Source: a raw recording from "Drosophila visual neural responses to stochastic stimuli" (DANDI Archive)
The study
The authors image neurons of the motion-detection circuit in the optic lobe of living Drosophila by two-photon microscopy while the flies view visual stimuli. They alter ion channel expression in single cell types to ask how the timing of excitatory and inhibitory inputs sets the speed tuning of motion detection.

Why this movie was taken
It is one of many recordings, of control and manipulated flies, collected to measure the response dynamics of individual cell types. This female is a control with no manipulation listed (Mi1_ArcLD). Mi1 neurons, excitatory medulla inputs to the direction-selective T4 cells, carry the voltage indicator ArcLight, which dims slightly on depolarisation. There is one grey fluorescence panel (excitation 930 nm). The clip runs 0 to 59.69 s in 195 frames, about 0.31 s apart, each averaging 4 raw frames, timed at a stated 13 Hz (a 3 Hz header is taken to be an error). Averaging and 1 px smoothing may hide fast or small signals. Stored frames appear already motion-corrected, so black margins or jumps may occur; bleaching is uncorrected. Contrast is fixed (gamma 0.8). Scale, orientation and the stimulus shown during the clip are unknown; stripes or uniform flicker are probably stray stimulus light. The clip was not chosen for its content and may be uneventful.

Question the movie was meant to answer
How does Mi1 membrane voltage, reported by ArcLight fluorescence, vary over time in a control fly during a visual-stimulus session, if any change is visible?

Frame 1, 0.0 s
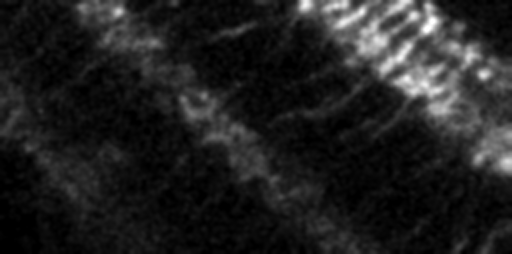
This is a living fly's medulla, where Mi1 neurons repeat roughly once per visual column and carry ArcLight in their membranes. Each Mi1 sends a thin neurite through the neuropil and arborises mainly in layers M1, M5 and M9–M10. The three labelled bands probably correspond to these layers. The brightest resolves into parallel, column-like processes, and fine neurites leave it toward the dimmer middle band. With orientation unknown, I can't say which outer band is M1 and which is M9–M10.

From other work, light increments reduce glutamate release from L1 and so relieve Mi1 of inhibition. Mi1 depolarises in a graded way and releases acetylcholine onto T4 dendrites in M10. T4 combines this excitation with differently timed inhibition to compute direction, so Mi1 kinetics help set speed tuning. This control fly gives the unmanipulated voltage time course. Depolarisation should appear as slight dimming, hyperpolarisation as brightening.

For now the arbors look intact, with continuous processes. Brightness differences between bands probably reflect membrane density, expression and focal depth rather than voltage, so one frame cannot show whether the cells are depolarised. It serves as a reference for later changes.

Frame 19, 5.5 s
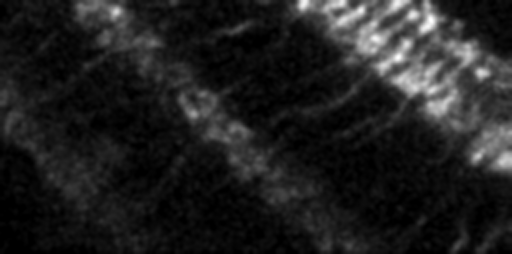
The Mi1 population shows no change shared by all layers over these 5.5 s, but it is not perfectly steady. Averaged over each layer, the brightest arbors stay within about 1%. The middle layer dims by 2–3% and the dimmest by about 4% near 3 s, and both recover by 5 s. Depolarisation would look like this, because ArcLight falls about 35% for a 100 mV step in cultured cells (PMC3842285), so a few percent could be some 10 mV. Yet the brightest arbors, which probably belong to the same cells, do not follow, so a small change in sampled depth is at least as likely. Responses shorter than the 0.31 s frame average could still be hidden.

Several thin neurites fade and return between frames while the arbors around them hold steady. They are so dim that photon noise alone could produce most of this, so their flicker says little about either voltage or movement. Fine processes between the middle band and the dimmest one support the earlier reading that Mi1 neurites run through all three layers, with the middle band as M5.

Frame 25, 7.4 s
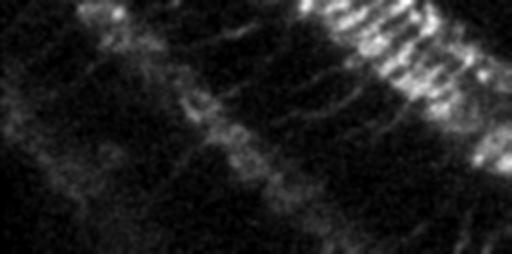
The Mi1 population shows no voltage change that can be separated from noise over these two seconds: averaged over each layer, the brightest and the middle arbors each drift upward by only about 1%, with no dimming that would indicate shared depolarisation. Mi1 signals in graded potentials around a resting level, so this fits a stable mean potential, with any brief responses too small or fast to see here.

Two neighbouring neurites leaving the brightest layer vary independently: at 6.8 s one is clear while the other is faint, and by 7.1 s the second is distinct again. Voltage should change ArcLight by only a few percent, so it cannot make a neurite nearly disappear. Each neurite has so little labelled membrane that photon noise is enough to explain this, and no shift of the focal plane is needed. Seen over several frames, both processes stay in place, as stable Mi1 membrane should.

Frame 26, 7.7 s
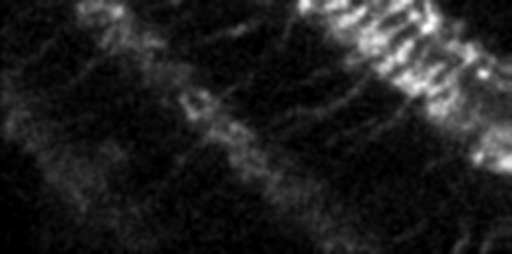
The Mi1 arbors are probably being sampled at a slightly different place here, with no sign of a shared voltage change. Within the brightest layer, neighbouring column-like processes change in opposite directions and alter their outlines: some patches split or fade while others sharpen, by more than photon noise should allow. The layer as a whole gains about 2%, while the middle layer loses about as much. Depolarisation would dim the same membrane without redrawing its shape, and input shared across columns should shift many Mi1 cells, and both of these layers, the same way. A small brain movement, perhaps from pulsation or muscle activity, explains the pattern better.

The neurites add little. One leaving the brightest layer becomes visible, a short segment nearby weakens, and several between the middle and dimmest layers become easier to follow, but noise alone could do this in a single frame. For this control fly, brightness changes in single processes are therefore poor evidence of voltage; averaging over whole arbors or a layer would be safer.

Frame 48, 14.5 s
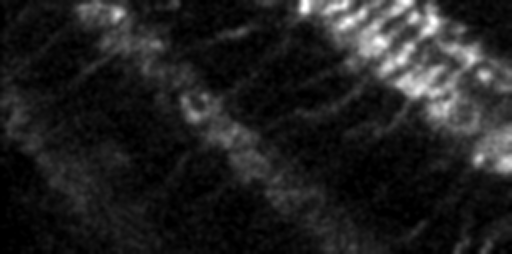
The Mi1 population stays near a steady mean voltage for another seven seconds: averaged over each layer, the columnar arbors and the middle-layer arbors each drift upward by only 1–2%, with no lasting dimming. In other recordings, Mi1 calcium responds to a 5 s light step with a peak that decays within about 2 s to a plateau (PMC6845231). A long bright step might therefore have left some lasting change, whereas a rapidly varying stimulus could drive the cells repeatedly yet leave their average potential almost unchanged. An unstimulated fly would look the same here, so this steadiness doesn't show whether the cells were responding.

One neurite leaving the brightest layer is faint at first, clearer by 9.8 s, weaker at 13.2 s and distinct again at 14.5 s, which photon noise could produce in so thin a process. A faint ring also stands out in a sparsely labelled part of the brightest layer at 14.5 s. It resembles the lasting ring in the middle layer, where Mi1 membrane perhaps encloses unlabelled tissue. A single frame is weak evidence for the newer one, and it could be noise.

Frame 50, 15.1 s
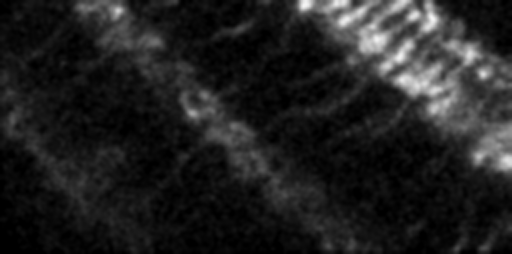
The Mi1 cells show no shared voltage change over this 0.6 s: the columnar arbors of the brightest layer and those of the middle layer hold their ArcLight brightness to within about 1%.

The faint ring in the sparsely labelled part of the brightest layer has already dissolved into diffuse signal by 14.8 s and stays that way at 15.1 s, so the earlier comparison with the middle-layer ring is weakened. Depolarisation should dim that membrane by a few percent and leave the ring's outline intact. The outline was most likely a chance pattern of photon noise on fine arbor branches too small to resolve. The middle-layer ring persists, as expected of a larger, denser structure.

One neurite crossing from the middle to the dimmest layer can be followed much further at 14.8 s, then nearly vanishes by 15.1 s. Noise in so dim a process is enough to explain this, so it is evidence of neither movement nor signalling.

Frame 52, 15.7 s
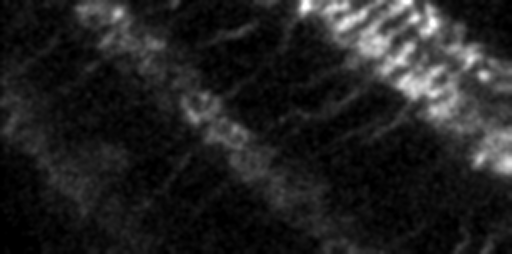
The Mi1 population still shows no shared depolarisation or hyperpolarisation: averaged over each layer, the columnar arbors and the middle-layer arbors change by only about 1%. The columnar arbors of the brightest layer are nonetheless redrawn between 15.1 and 15.7 s by more than photon noise allows, with a sideways shift of the tissue at 15.4 s. The brain therefore probably moved slightly, since voltage would not change the arbors' shape.

One neurite, only a trace at 15.1 s, emerges in pieces at 15.4 s. By 15.7 s it can be followed from the brightest layer almost to the lasting ring in the middle layer. The neurite between the middle and dimmest layers also returns. This strengthens the view that Mi1 neurites link the layers, although the flicker of such dim processes may be no more than noise.

Next to the lasting ring, a patch of middle-layer arbor shows a ring-like outline too. It was also visible at 5.5 and 7.1 s, so it is probably real arbor structure. The pair may be arbors of neighbouring columns, each enclosing unlabelled tissue.

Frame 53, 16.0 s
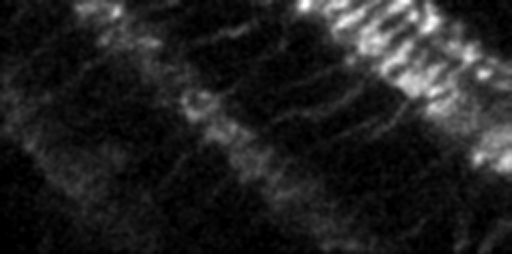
The Mi1 population still shows no shared voltage change: over this 0.3 s the brightest and middle layers lose only about 1%, close to the frame-to-frame scatter, while the dimmest gains about as much.

Within the brightest layer, beaded patches of one process join into a continuous oblique strand. A rounded patch nearer the sparsely labelled region stretches along the same column axis, and a small spot sharpens at the layer's inner edge. Membrane cannot be rebuilt this fast, and voltage would not redraw its outline. The brain movement seen just before has probably left the plane cutting these processes slightly differently, with noise contributing.

The neurite running toward the lasting ring breaks up midway, while a neighbour becomes easier to follow toward the middle layer, as noise could do. The second ring has blurred into diffuse arbor, but a single noisy frame cannot remove a structure already seen at several times, so paired rings in neighbouring columns remain possible.

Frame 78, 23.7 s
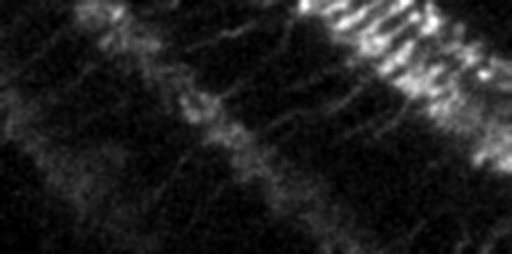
The Mi1 population dims slightly and recovers over these 7.7 s, in a way single frames hardly show. Averaged over each layer, the brightest arbors fall about 2% by 17.8 s, while the middle layer falls nearly 3% and the dimmest several percent by about 19.7 s. All recover by 22–23 s. A graded depolarisation of the Mi1 cells would dim ArcLight in this direction. But the layers are not in step, and the image blurs at 20.3 s, so brain movement is at least as likely.

The columnar arbors of the brightest layer also begin to change their outlines gradually from about 16 s. Over these seconds some strands strengthen and others fade by more than noise allows, while the layout stays the same. This fits the plane drifting slowly to a new depth rather than membrane remodelling, since adult arbors are not expected to rebuild in seconds.

The process running toward the lasting ring can be followed almost continuously by 23.7 s from the brightest layer to the middle layer beside the ring. Past the middle layer, two processes continue toward the dimmest layer. This fits Mi1 neurites crossing the layers, although no single cell can be traced through all three. The ring persists.

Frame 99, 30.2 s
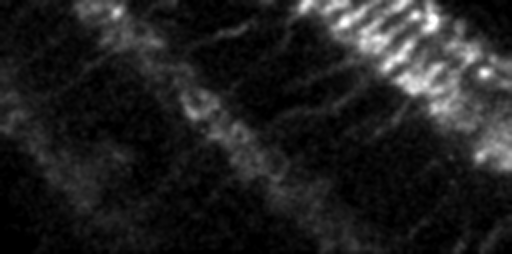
The Mi1 population shows no sustained depolarisation over another 6.5 s. The brightest layer brightens by about 2% at 26.5–27.7 s and returns by 29 s, while the middle layer stays within about 1%. Brightening would mean hyperpolarisation, but a voltage change should reach both arbors of the same Mi1 cells, so a depth change in one layer is the likelier cause. The outlines of the columnar arbors keep changing slowly, as they would if the sampled depth were still drifting.

The process reaching the middle layer beside the lasting ring fades early and is only a trace by 30.2 s. Past the middle layer, one neurite toward the dimmest layer becomes easier to follow, while another, still visible at 28.9 s, nearly disappears. Voltage should not do this, but photon noise in such dim processes can.

Beside the lasting ring, the smaller ring-like outline shows again at 30.2 s. Its return at the same place supports a real arbor structure, so neighbouring Mi1 arbors may each enclose unlabelled tissue.

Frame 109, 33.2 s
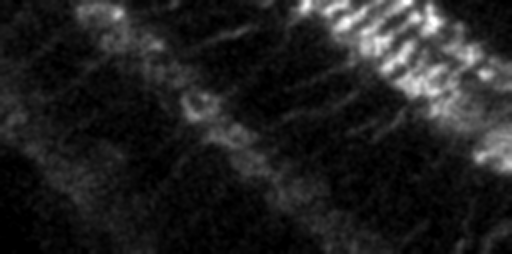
The Mi1 population dims in all three layers during these 3 s, by about as much as a real voltage response might. Averaged over each layer, the brightest arbors lose about 2% by 31.4 s. The middle layer loses 4–5% and the dimmest about 6% by 32 s. The brightest layer has partly recovered by 33.2 s, the other two less so. This is the direction of a graded depolarisation lasting a second or two. However, the columnar arbors are redrawn as the dimming begins, the image blurs at 31.4 and 32.3 s, and the layers are out of step. The brain therefore probably moved through the focal plane; a smaller voltage response beneath this cannot be excluded.

In the brightest layer, a thin strand beside an isolated bright spot is clear at 30.8 s, weak by 31.7–32.3 s and visible again by 32.6 s. A neurite running from that layer to the lasting ring can be followed nearly end to end at 31.1 s, then is only a trace by 33.2 s. Such reversals fit movement and photon noise, not regrowth.

The lasting ring blurs at 30.8 s, looks partly open at 32.3–32.6 s and closes again by 33.2 s, which noise alone could produce. Both rings stay in place.

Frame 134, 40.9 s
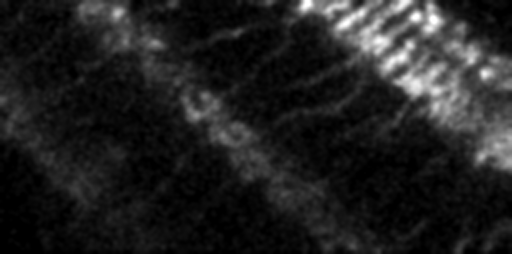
The Mi1 arbors of the brightest layer gradually brighten by 3–4% between about 34 and 39.4 s and stay raised to 40.9 s. Most of the layer takes part, including its diffuse stretch. A hyperpolarisation shared by many Mi1 cells would look like this. Yet the middle layer gains only 1–2% after recovering from its earlier dimming, and the dimmest does not follow. The outlines of the columnar arbors also keep changing, so a slow shift of the plane into denser arbor is the likelier cause.

The small ring beside the lasting one shows at 35.7 s and again at 39.7 and 40.9 s, so it is very probably a real structure that noise often hides. By 40.9 s one neurite can be followed from the brightest layer to the lasting ring, and a neighbour runs almost to the middle layer near the smaller ring. This fits adjacent columns each contributing a middle-layer arbor, although neither neurite visibly joins its ring.

Elsewhere, a neurite toward the dimmest layer is clear at 36.9–38.5 s and broken by 40.9 s, while two others strengthen. These changes are no larger than noise would give in such thin processes.

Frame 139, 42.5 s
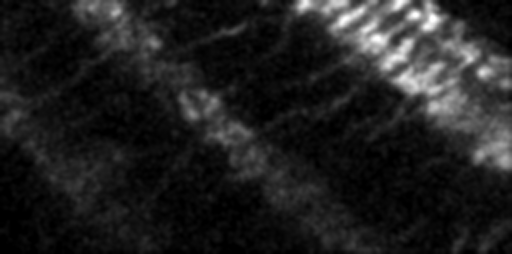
The Mi1 arbors lose the brightness they had gained: averaged over each layer, the brightest falls by about 4% between 41.5 and 42.5 s and the middle layer by about 2%. The direction fits depolarisation, and so does the sharing between layers. But the image blurs at 42.2 s, while the fluorescence is falling, so brain movement probably accounts for much of the drop.

The small ring beside the lasting one stays recognisable through 41.8 s, which strengthens the case that it is real arbor structure, then blurs by 42.2–42.5 s. The neurite approaching it, which stopped just short of the middle layer at 40.9 s, can be followed almost to the arbor edge as this happens. The neurite to the lasting ring does the opposite, leaving mainly its stretch near the brightest layer. Movement and photon noise explain this flicker better than voltage. A separate neurite seems to serve each neighbouring arbor, although neither junction is resolved.

Past the middle layer, the neurite broken at 40.9 s is nearly continuous to the dimmest layer at 42.5 s. This again fits Mi1 processes linking those layers.

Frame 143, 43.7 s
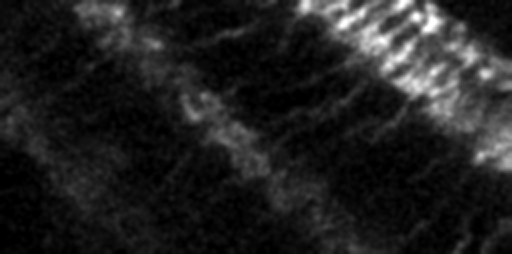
The Mi1 arbors begin to recover after the recent dimming. The middle layer is at its lowest at 42.8 s and regains about 3% by 43.7 s, while the brightest layer stays steady at a level below its earlier peak. Fluorescence that returns within a second or two could be a membrane potential returning to rest or tissue settling back after a movement, and these frames cannot tell which.

The link between neurites and middle-layer arbors gains some support. A short stub at the edge of the lasting ring shows at 42.8, 43.1 and 43.7 s, lying roughly in line with the neurite coming from the brightest layer. It is probably that neurite's last stretch, although a gap remains. The neighbouring process now seems to divide before the middle layer. This could be a branch or two overlapping neurites, and one frame cannot decide.

The lasting ring looks closed at 43.4 s and partly open at 43.7 s, while the neurite toward the dimmest layer breaks into fragments as another leaving the brightest layer sharpens. Photon noise alone can produce such single-frame changes.

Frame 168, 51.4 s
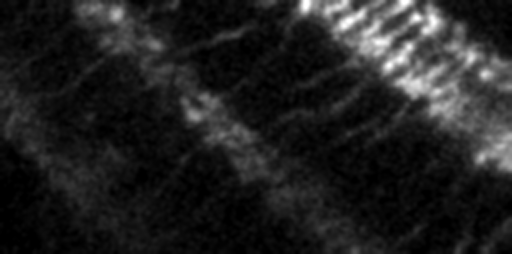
The Mi1 population is at its steadiest over these 7.7 s. Averaged over several frames, the brightest layer stays within about 1%, and the middle layer rises only 1–2%, with no dimming that would suggest shared depolarisation. The outlines of the columnar arbors also hardly change, so when the tissue stays still, the mean ArcLight signal does too.

The anatomy becomes firmer. The stub at the edge of the lasting ring is probably the last stretch of a neurite from the brightest layer, because that process can be followed faintly across the former gap at 47.4 s and again at 51.4 s. Whether its membrane joins the ring remains unresolved. The neighbouring process shows no clear division in the later frames, and a short second neurite lies close to its end, so the branch suggested at 43.7 s was more likely overlap.

Past the middle layer, the fragmented neurite becomes nearly continuous toward the dimmest layer by 48.9 s and remains so at 51.4 s. A ring-like outline in the arbor beside the lasting ring is clear at 50.2 s, then blurs by 51.4 s. Noise is enough to explain the flicker of such faint structures.

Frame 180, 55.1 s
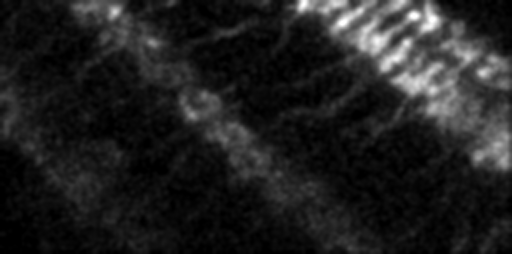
The Mi1 arbors hold steady until about 54 s and then begin to dim together. By 55.1 s both the brightest and the middle layer have lost roughly 4–5% of their level at 52.3 s. Depolarisation shared by many Mi1 cells would give this direction and size. But the brain also moved: a faint dark margin at the field's edge at 55.1 s probably marks a motion correction, and the tissue is displaced in that frame. An accompanying depth shift could dim both layers, so the cause stays open, with movement favoured.

The lasting ring looks closed at 52.6 s, partly open at 54.5 s and closed again at 55.1 s, which noise alone could produce. The neurite approaching it is traceable across much of the gap at 52.6 s, but by 55.1 s mainly its stretch near the brightest layer and the stub beside the ring remain. Past the middle layer, the two neurites toward the dimmest layer also lose their far stretches, while the wavy neighbour leaving the brightest layer stays easy to follow.

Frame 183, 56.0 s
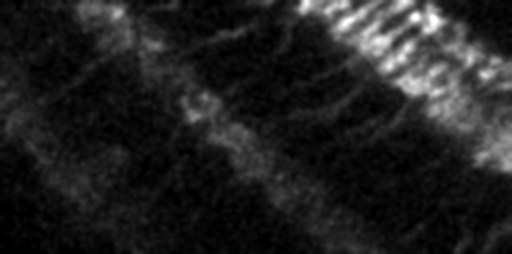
The Mi1 arbors stay dim in both main layers through most of this 0.9 s. The brightest layer reaches its lowest point at 55.7 s, some 4–5% below its level a few seconds earlier, and regains about 3% by 56.0 s. The middle layer is lowest at 55.4 s and is still low at 56.0 s. The dimming therefore spans several frames, in the direction of depolarisation.

Movement is the better-supported cause. At 55.7 s the columnar processes of the brightest layer lose their sharpest peaks and neighbouring patches run together, and by 56.0 s they separate again. Depolarisation should dim ArcLight along the membrane without blurring its outline, so the brain probably moved while the averaged raw frames were being collected. In-plane blur only spreads light, so the loss over a whole layer also needs a shift in depth or a voltage response. These frames cannot exclude a small one.

Past the middle layer, one neurite regains the far stretch it had lost at 55.1 s, while the other stays faint after a brief reappearance at 55.4 s. The wavy process leaving the brightest layer weakens toward its far end, and the lasting ring keeps its place.

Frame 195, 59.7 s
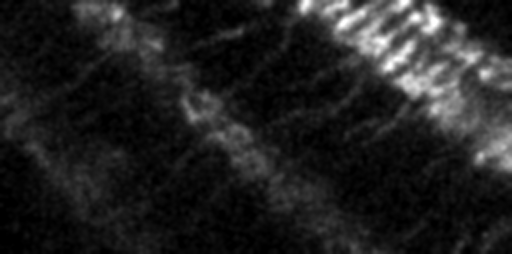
The Mi1 population recovers from the dimming near 55–56 s. The brightest layer climbs back within a second and keeps rising to the end, and the middle layer follows by about 58 s. A reversible dip of this kind could be either a graded depolarisation or tissue returning to its old depth.

By 59.7 s, the neurite approaching the lasting ring can be followed faintly from the brightest layer to the stub beside it, and the wavy neighbour nearly reaches the middle layer close to the smaller ring. The lasting ring is closed at 57.8 s, with small ring-like outlines beside it, and looks partly open at 59.1 s, a difference within noise. This fits neighbouring Mi1 arbors with unlabelled centres, although no junction is resolved.

Across about 60 s, the brightest layer ends a few percent brighter than it began, as the plane drifted slowly through its arbors, and the middle layer ends about where it started. Several brief dips of 2–5% interrupted this. Bleaching therefore did not dominate. Deciding whether any dip was voltage would need the stimulus times and a marker insensitive to voltage.

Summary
Mi1 neurons recur about once per visual column and carry ArcLight in their membranes. From other work, each has dendrites in M1 and M5 (PMC7655108) and output in M9–M10 (PMC6845231). Light increments depolarise Mi1, which releases acetylcholine onto T4 dendrites, supplying excitation that T4 combines with differently timed inhibition.

In this control fly, three arbor bands, the middle one probably M5, look steady by eye from 0 to 59.7 s. Averaged over each layer, however, they are not flat. The brightest layer gained 3–4% overall while its strands slowly changed outline, mostly from about 16 s on, which fits a drift in sampled depth. Dips of 2–5% in the middle layer came near 3, 19–20, 32, 43 and 55–56 s. All but the first were shared with the brightest layer, though not always in step. The image blurred during or just after these four (20.3, 31.4–32.3, 42.2 and 55.7 s), so movement is the likelier cause.

Thin neurites faded and returned from frame to frame, mostly as photon noise would make them do. A neurite could be followed from the brightest layer to the edge of a lasting middle-layer ring, and others ran toward the dimmest layer, though no single cell was traced through all three.

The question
The movie answers this only partly. No large or lasting voltage change is visible. Layer-averaged ArcLight varies by a few percent over seconds: it dips near 32 and 55–56 s and rises in the brightest layer at 34–41 s. ArcLight loses about 35% for a 100 mV step in cultured cells (PMC3842285), so such changes could correspond to some 10 mV, but blur, depth drift and poor agreement between layers make movement at least as good an explanation. In two other control flies of this dataset, layers dimmed together by about 10–20%, again while the image itself changed.

It does not reveal Mi1 response dynamics. Responses shorter than the 0.31 s frame average could vanish, and the stimulus is unknown, so neither steadiness nor the dips can be tied to visual input. Arbor-averaged traces, motion-checked and aligned to the stimulus, are needed.

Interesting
1. Shared dimming recurs at intervals of about 11–13 s from 19–20 s onward. It could follow a repeated stimulus, bouts of fly movement, or chance. That the dips exist is fairly certain; their cause and regularity are not. Stimulus times, a voltage-insensitive second marker in Mi1 and a video of the fly would separate these.

2. A middle-layer arbor forms a lasting ring, with a smaller ring beside it that also persists when frames are averaged. Ring-like outlines also appear in this layer in other control flies. Both rings are fairly certain; what fills them is not. The neurites run within the imaging plane, so a closed ring there would not simply be a cross-section of another columnar process unless the plane is tilted. It may enclose a pocket of unlabelled tissue or a process crossing the columns. A z-stack with a second marker, or electron-microscopy reconstructions, would test it.

3. Labelled membrane differs strongly between and within layers: dense parallel strands, a dim diffuse stretch beside them, and diffuse dim arbor elsewhere. Arbor density, uneven ArcLight expression or trafficking, and depth could all contribute. The difference is certain; its cause is not. Comparing ArcLight with a neutral membrane marker, and using ΔF/F per layer, would test it.

